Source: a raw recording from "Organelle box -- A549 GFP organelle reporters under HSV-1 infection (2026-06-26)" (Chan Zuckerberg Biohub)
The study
Live A549 human lung adenocarcinoma cells, each well carrying one GFP-tagged organelle marker, are left uninfected or infected with mCherry-tagged herpes simplex virus 1 at MOI 3 and filmed on a spinning-disk confocal. For this marker there are 32 infected fields (wells B1, C1) and 9 uninfected fields (well A1).

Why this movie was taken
It is one field of many in a collection made to follow organelle reporters with and without infection; it was not chosen for what it shows. This is infected well B1. Top left: GFP-tagged NPM1, a nucleolus marker (maximum projection, which may not span the cells' whole depth). Top right: label-free phase, one plane. Bottom left: the virus's mCherry, which fills infected cells, one plane. Bottom right: Hoechst (DNA), one plane. 0.352 µm per pixel. Seven frames, at 0, 3, 6, 9, 12, 15 and 18 h after virus was added; cells can move, divide or detach unseen between frames. Fluorescence is shown at fixed contrast with gamma 0.7, and the brightest parts can saturate. No correction for bleaching, drift or focus. Fields of one well may overlap.

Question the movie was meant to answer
Do NPM1 distribution, DNA staining, cell shape and viral mCherry signal change over 18 h after virus is added, and if so when and in which cells?

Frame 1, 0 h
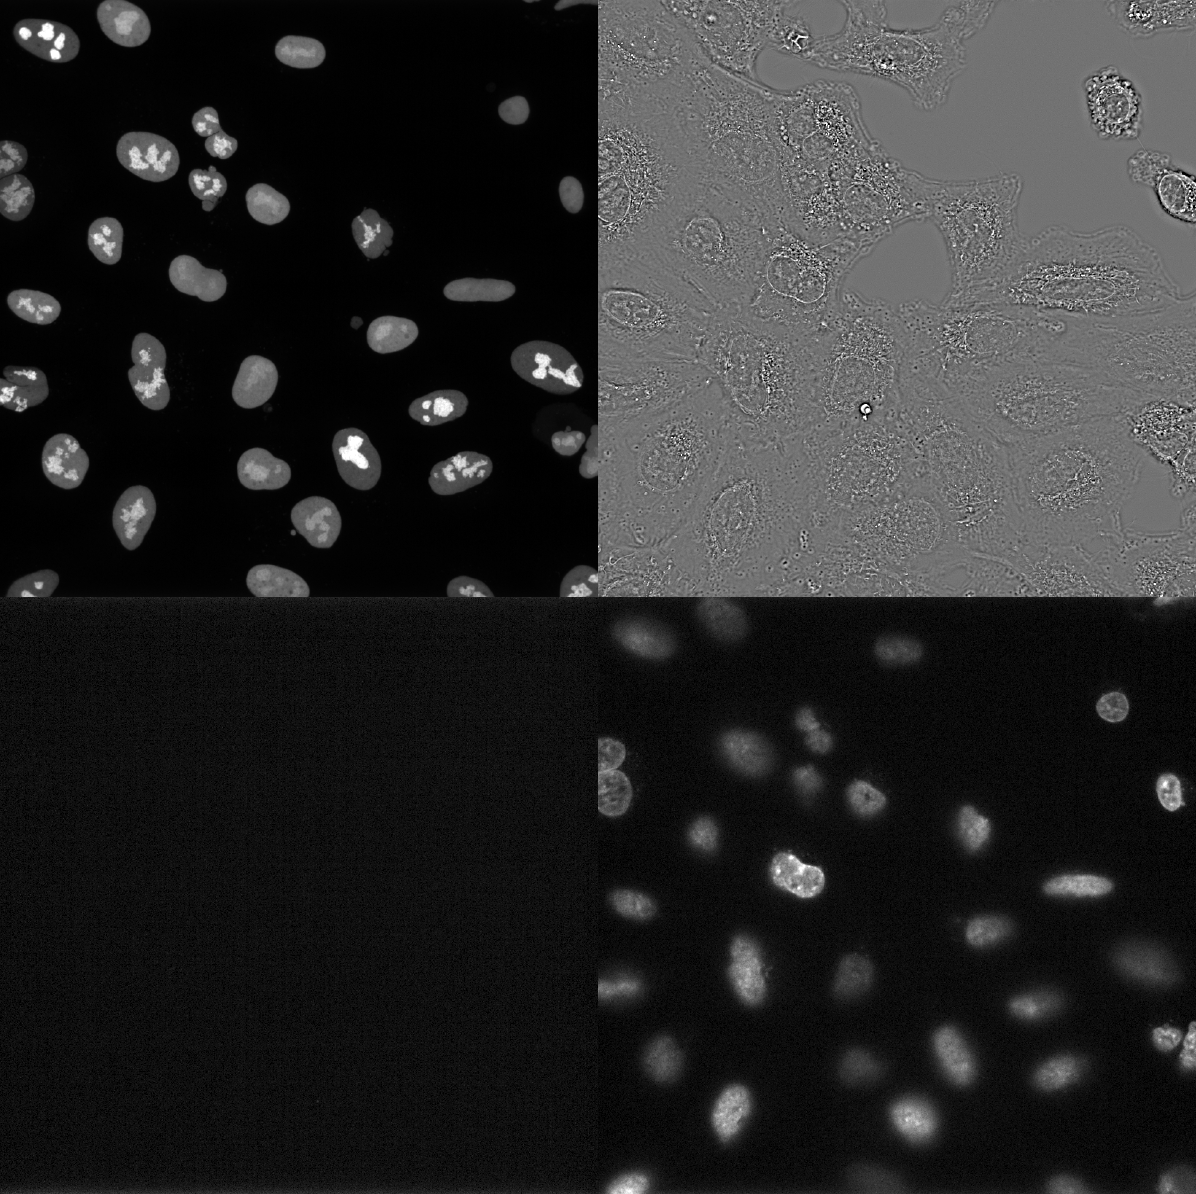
These A549 lung cells carry GFP on NPM1, an abundant nucleolar protein that forms pentamers and binds ribosomal RNA and arginine-rich proteins (PMC5827731). It concentrates in the granular component, where ribosomal subunits mature, and exchanges continuously with a nucleoplasmic pool, so its distribution reports nucleolar organisation. HSV-1 delivers its genome into this same nucleus. In other studies, its replication compartments expand there, push host chromatin to the margin (PMC6832731) and disperse NPM1 with help from the viral protein UL24 (PMC3019417). The experiment asks whether NPM1 and DNA reorganise as viral mCherry appears.

At 0 h no cell shows mCherry above background, as expected before viral genes have had time to make the reporter; this cannot tell us which cells have taken up virus. Most cells are flat, spread and touching neighbours around open gaps, though a few beside the gaps are compact and granular. Many nuclei hold bright, lobed NPM1 bodies over a dimmer nucleoplasm, but others are nearly uniform or have only faint nucleoli, including a bilobed nucleus with patchy, bright Hoechst and small nuclei in compact cells. One compact cell at the edge already has a dim NPM1 haze in its cytoplasm. Since this variation is present at the start, it probably reflects differences in reporter level, cell-cycle stage or pre-existing stress. Neither diffuse nor cytoplasmic NPM1 alone can therefore be taken as a sign of infection later.

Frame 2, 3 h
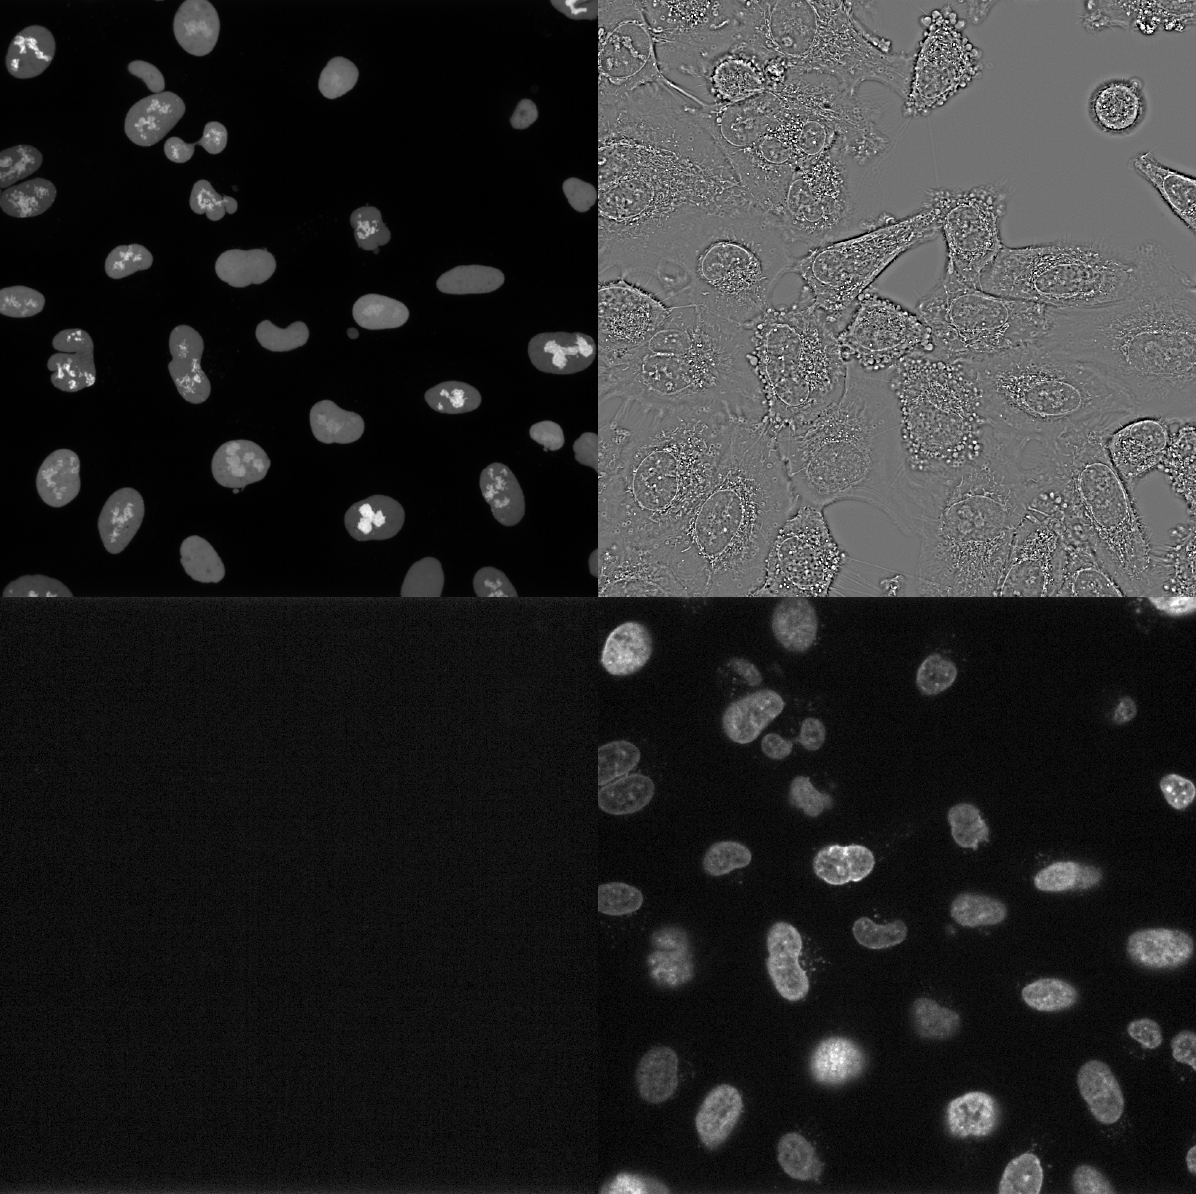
The cells are pulling in their edges and their nucleoli are loosening, before any mCherry rises above background. Several formerly flat cells have narrowed and are fringed with rounded blebs, with new gaps opening between some neighbours. This suggests actomyosin contraction and weakened adhesion. Uninfected fields imaged on the same schedule keep filling their gaps, so imaging alone is unlikely to be the cause; early infection or exposure to the inoculum fits better.

In several nuclei NPM1 has gone from compact lobes to thinner, broken clusters, and the bilobed nucleus has lost its faint nucleolar pattern and is now uniform. Nuclei with clearly concentrated NPM1 fall from about 78% to 64%, whereas the share is unchanged in uninfected fields. Probably NPM1 is shifting from the granular component into the nucleoplasmic pool, as ribosomal RNA synthesis declines or viral proteins act on nucleoli; neither is reported here. The response is uneven: one nucleus keeps large, bright lobes. One pair of small nuclear lobes has moved apart but stays joined by a thin NPM1-containing bridge, so they are probably parts of one misshapen nucleus or an incomplete division.

Hoechst shows no consistent chromatin displacement to the nuclear margin; its sharper texture may partly reflect focus. Without mCherry, none of this can yet be assigned to infection in any single cell.

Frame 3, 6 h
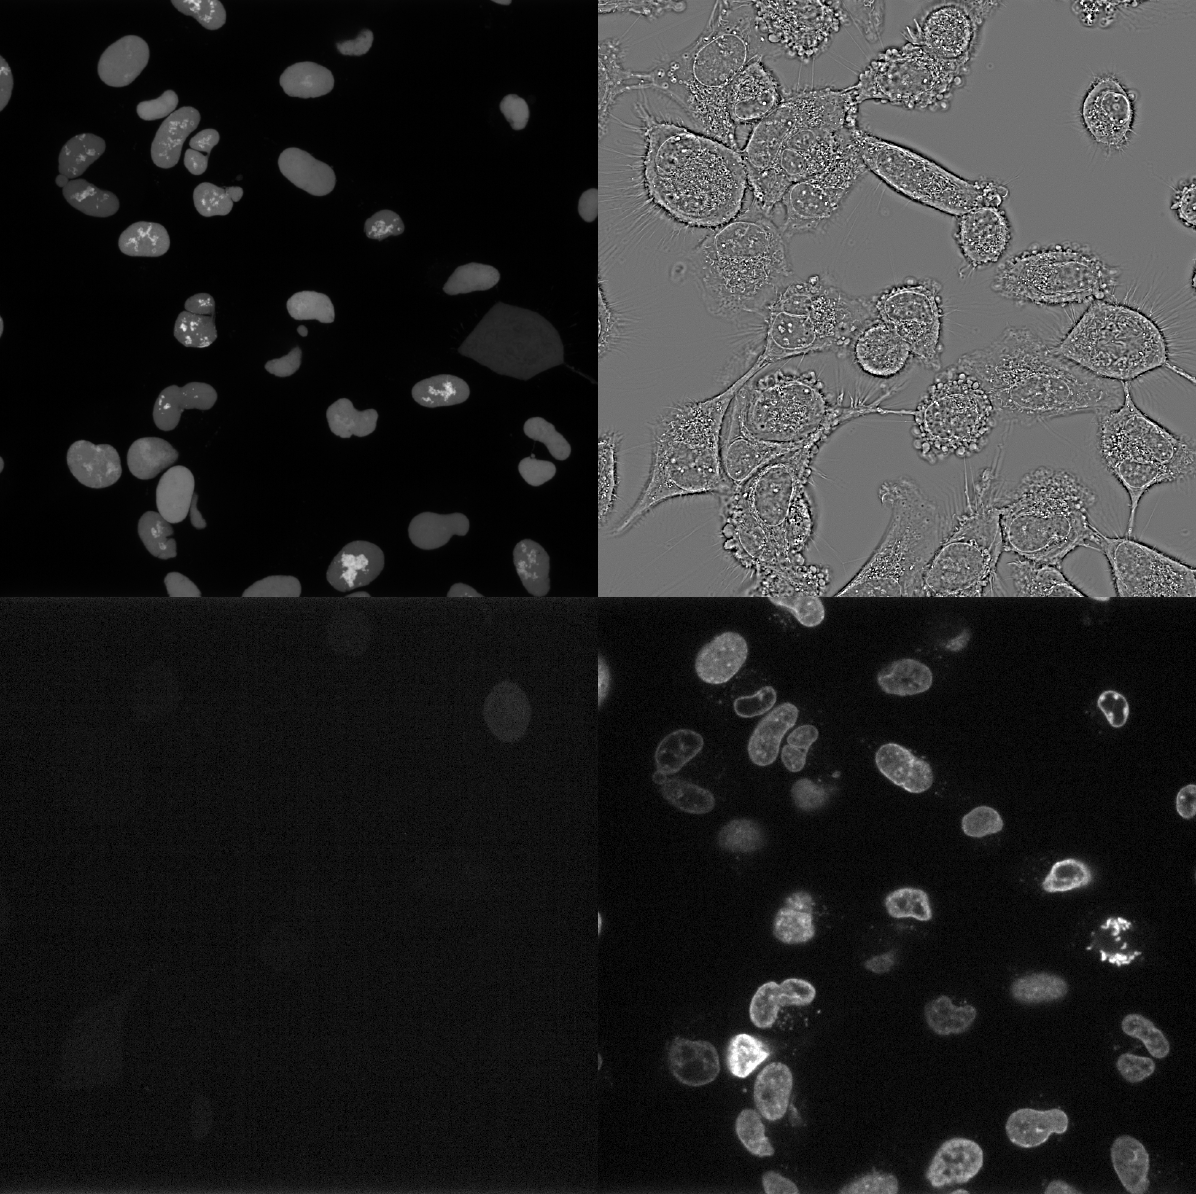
Infection is now becoming detectable, cell by cell. The isolated compact cell beside the large gap shows the clearest mCherry. Its Hoechst is pushed into a bright rim around a dark interior and its NPM1 is nearly uniform, a combination that fits expanding viral replication compartments, though no viral DNA is labelled. A few other cells have mCherry just above background, and at least one small nucleus among them is also rimmed. Other rimmed nuclei lack clear mCherry, so chromatin may rearrange before the reporter is detectable, or for another reason.

Many cells have retracted further, leaving fine retraction fibres, including cells without evident mCherry; nucleolar loss is similarly uneven, and one nucleus still has large, bright lobes.

One mCherry-negative cell has NPM1 throughout its cytoplasm and scattered, condensed chromosomes. Its nuclear envelope has probably broken down in prometaphase, perhaps abnormally since the cell stays angular, so this NPM1 dispersal is mitotic rather than evidence of infection.

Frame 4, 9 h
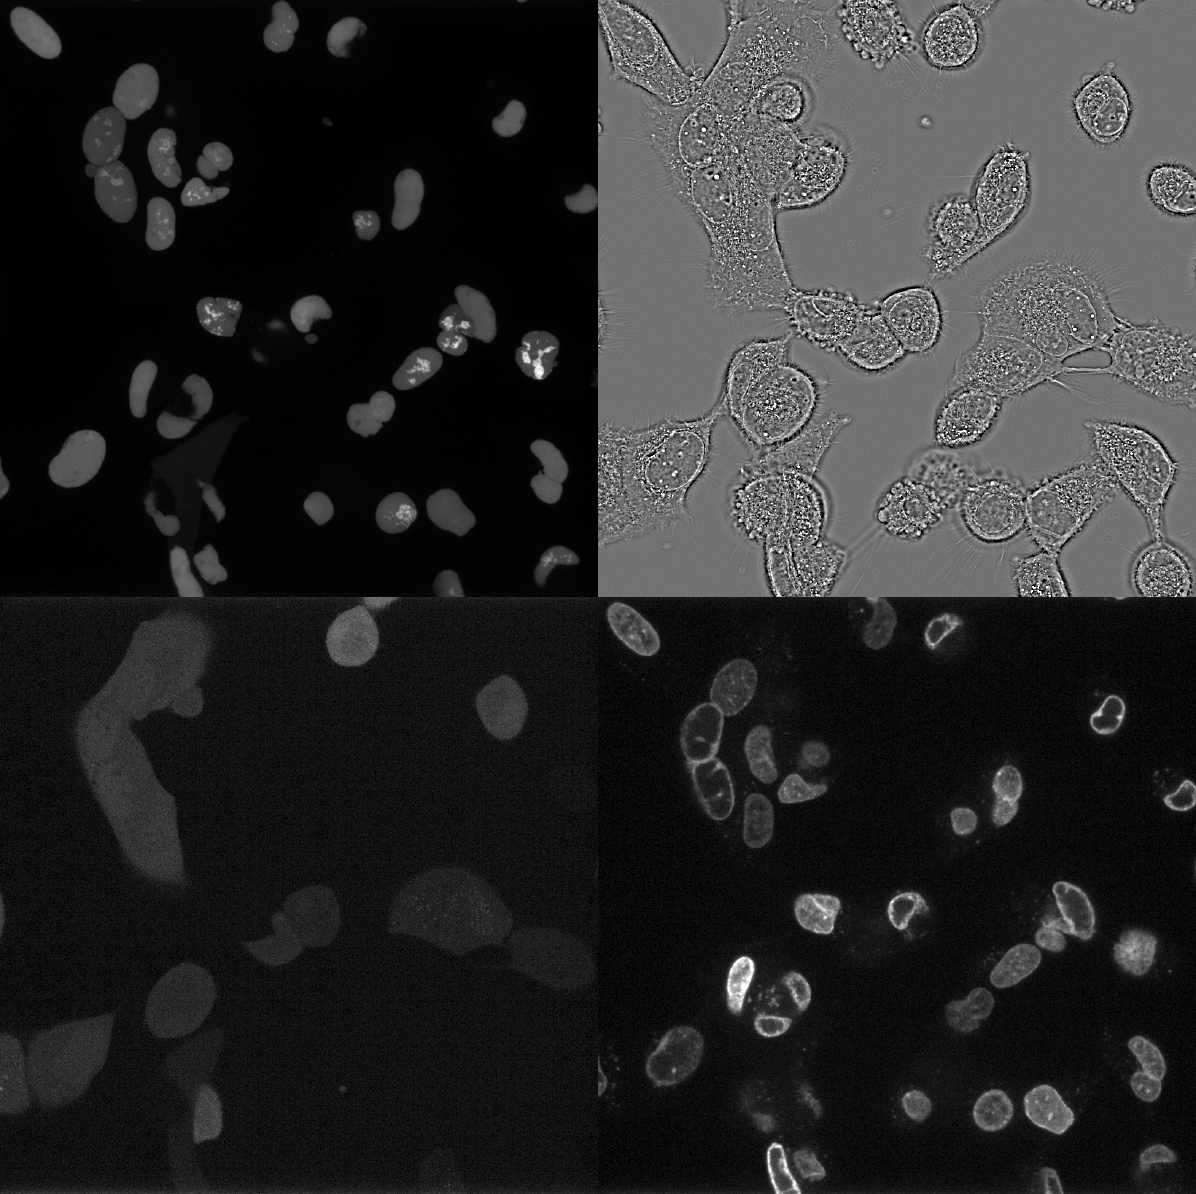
Infection has moved into strong reporter expression: mCherry now fills many cells, at levels that differ severalfold. Several nuclei already rimmed at 6 h, when mCherry was barely detectable, now lie in clearly positive cells, supporting the idea that chromatin rearranges before the reporter is easily seen.

The two large nuclei of a binucleate cell, which touch a small nuclear body at one end and are not the small bridged lobes of 3 h, have enlarged from about 190 to 260 µm² each. Their Hoechst is confined to a thin rim and internal strands and their NPM1 reduced to small spots in a diffuse pool, as expanding replication compartments could cause. They share a flat expanse of even mCherry with other nuclei and no clear boundaries, suggesting viral glycoprotein-driven fusion, though overlapping cells remain possible.

Several mCherry-negative cells keep large nucleoli, but others have uniform NPM1, so nucleolar loss is not seen only where the reporter is on. Conversely, a dimly positive cell near the earlier mitotic one has bright NPM1 lobes in one irregular nucleus; if it is the same cell, it probably left mitosis without dividing and rebuilt nucleoli. Another faintly positive cell now has dim NPM1 throughout its cytoplasm. No condensed chromosomes are seen in it, so a leaky envelope or recent exit from mitosis is likelier than ongoing mitosis.

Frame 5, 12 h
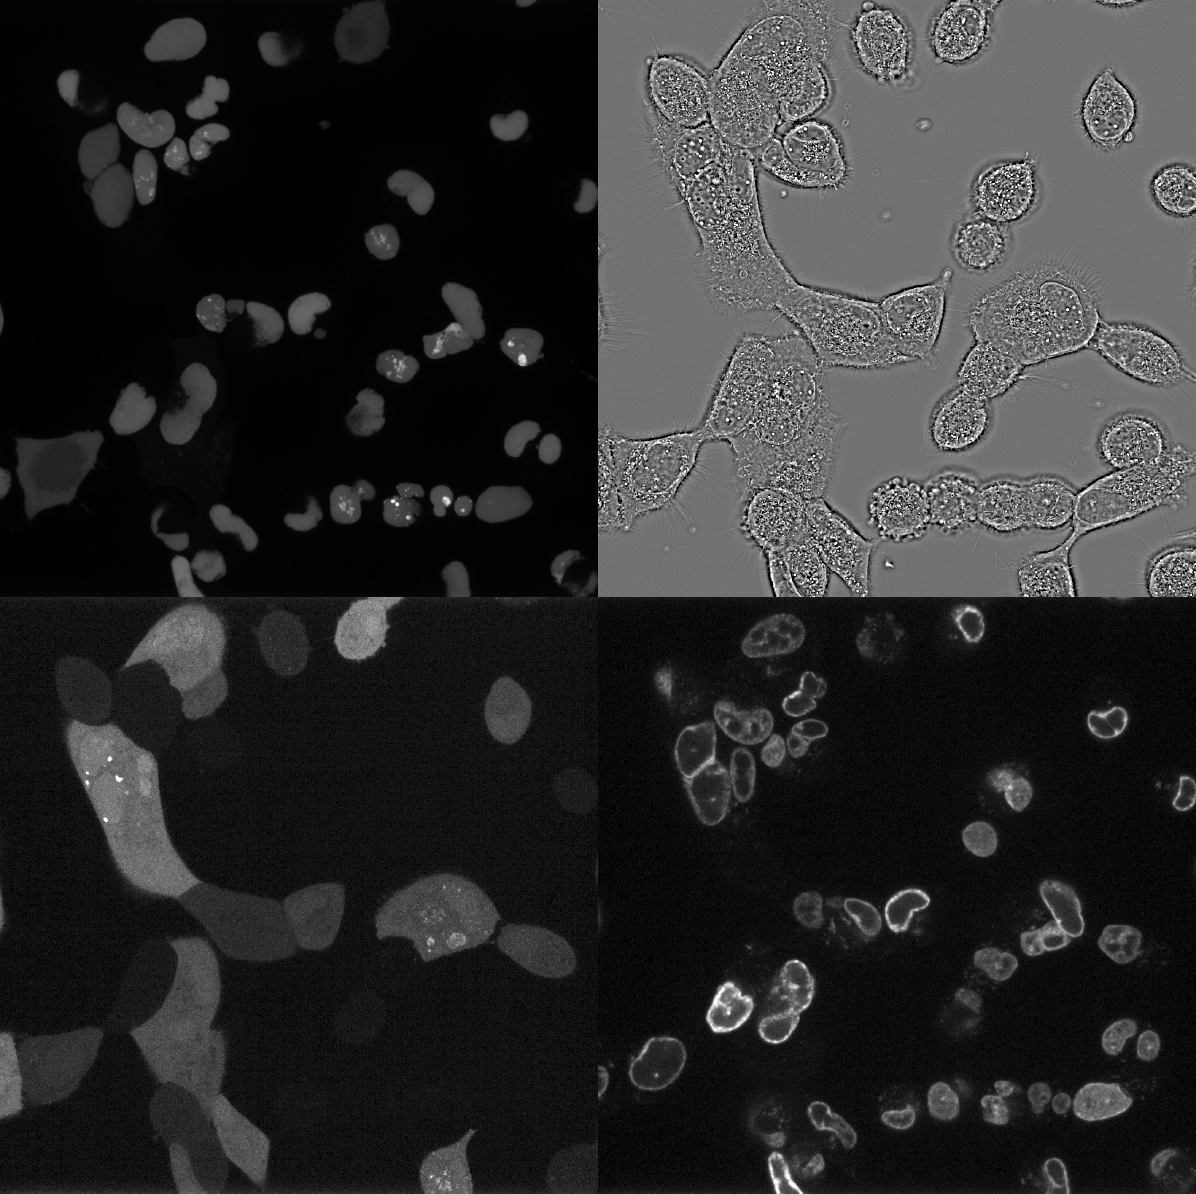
Infection is deepening unevenly: mCherry has risen sharply in many cells and appeared in more, while others remain negative. In the strongly positive binucleate cell mCherry is brighter in the nuclei than in the cytoplasm, and most of its bright spots overlie the paired nuclei or their edges. A second bright cell has spots over nuclear lobes and some outside them. They may be reporter aggregates or virus-related assemblies.

The irregular nucleus that kept bright NPM1 lobes at 9 h now holds only a few compact bodies, as its Hoechst opens dark areas and its mCherry increases. The paired nuclei have lost their remaining NPM1 spots. In these cells nucleolar breakdown thus accompanies infection, whereas a row of rounded cells with almost no mCherry retains bright NPM1 bodies.

Two more infected cells have now released NPM1 into their cytoplasm: the angular one, whose nucleus retained it at 9 h, and the brightest mCherry cell. Both keep a Hoechst rim, so a leaky nuclear envelope or failed retention is likelier than mitosis. The haze seen in another cell at 9 h is about threefold dimmer and now lies in an expanse of even mCherry that also holds its oval neighbour's two nuclear lobes; probably these two cells have merged and diluted it.

Dim cells now interrupt the upper suspected syncytium, but the bright parts on either side still have similar mCherry, so fusion beneath them and separate cells both remain possible.

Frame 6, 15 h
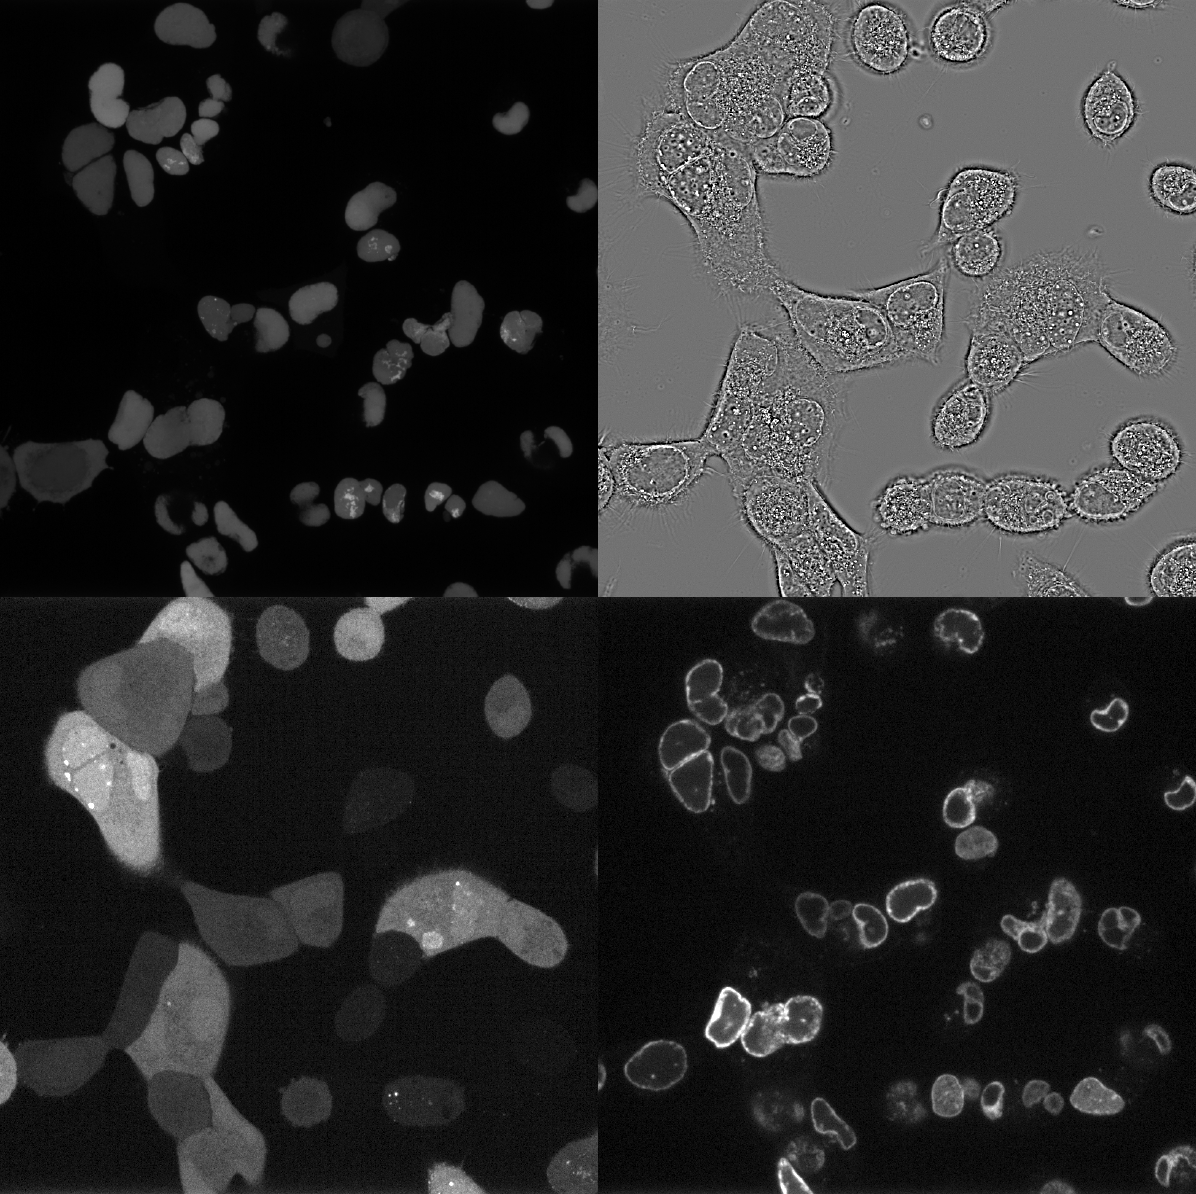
Infection is still spreading and some neighbours now appear to be fusing. At 12 h a dim oval cell and the darker flat cell beside it had separate outlines; now their nuclei lie in one expanse with no sharp mCherry boundary. It is several times brighter than either was, so mixing alone cannot explain it and expression must also have risen. Viral glycoproteins could drive such fusion, but overlap is not excluded. The spotted cell with a second nuclear group now touches its oval neighbour without the dark gap of 12 h. The neighbour stays about a third dimmer and phase still outlines it, so contact or overlap is likelier than a shared cytoplasm.

The oval neighbour's nucleus has lost much of its bright NPM1 as its Hoechst opens dark cavities. Elsewhere, a newly faint mCherry cell has a sharp Hoechst rim.

Two cells in the rounded row are now dimly positive. One still has bright NPM1 bodies, so nucleoli can outlast early reporter expression. The angular cell keeps its cytoplasmic NPM1, and another infected cell shows a faint cytoplasmic haze, possibly early leakage. By contrast, the first haze, seen at 9 h, has nearly faded, so cytoplasmic NPM1 does not always persist.

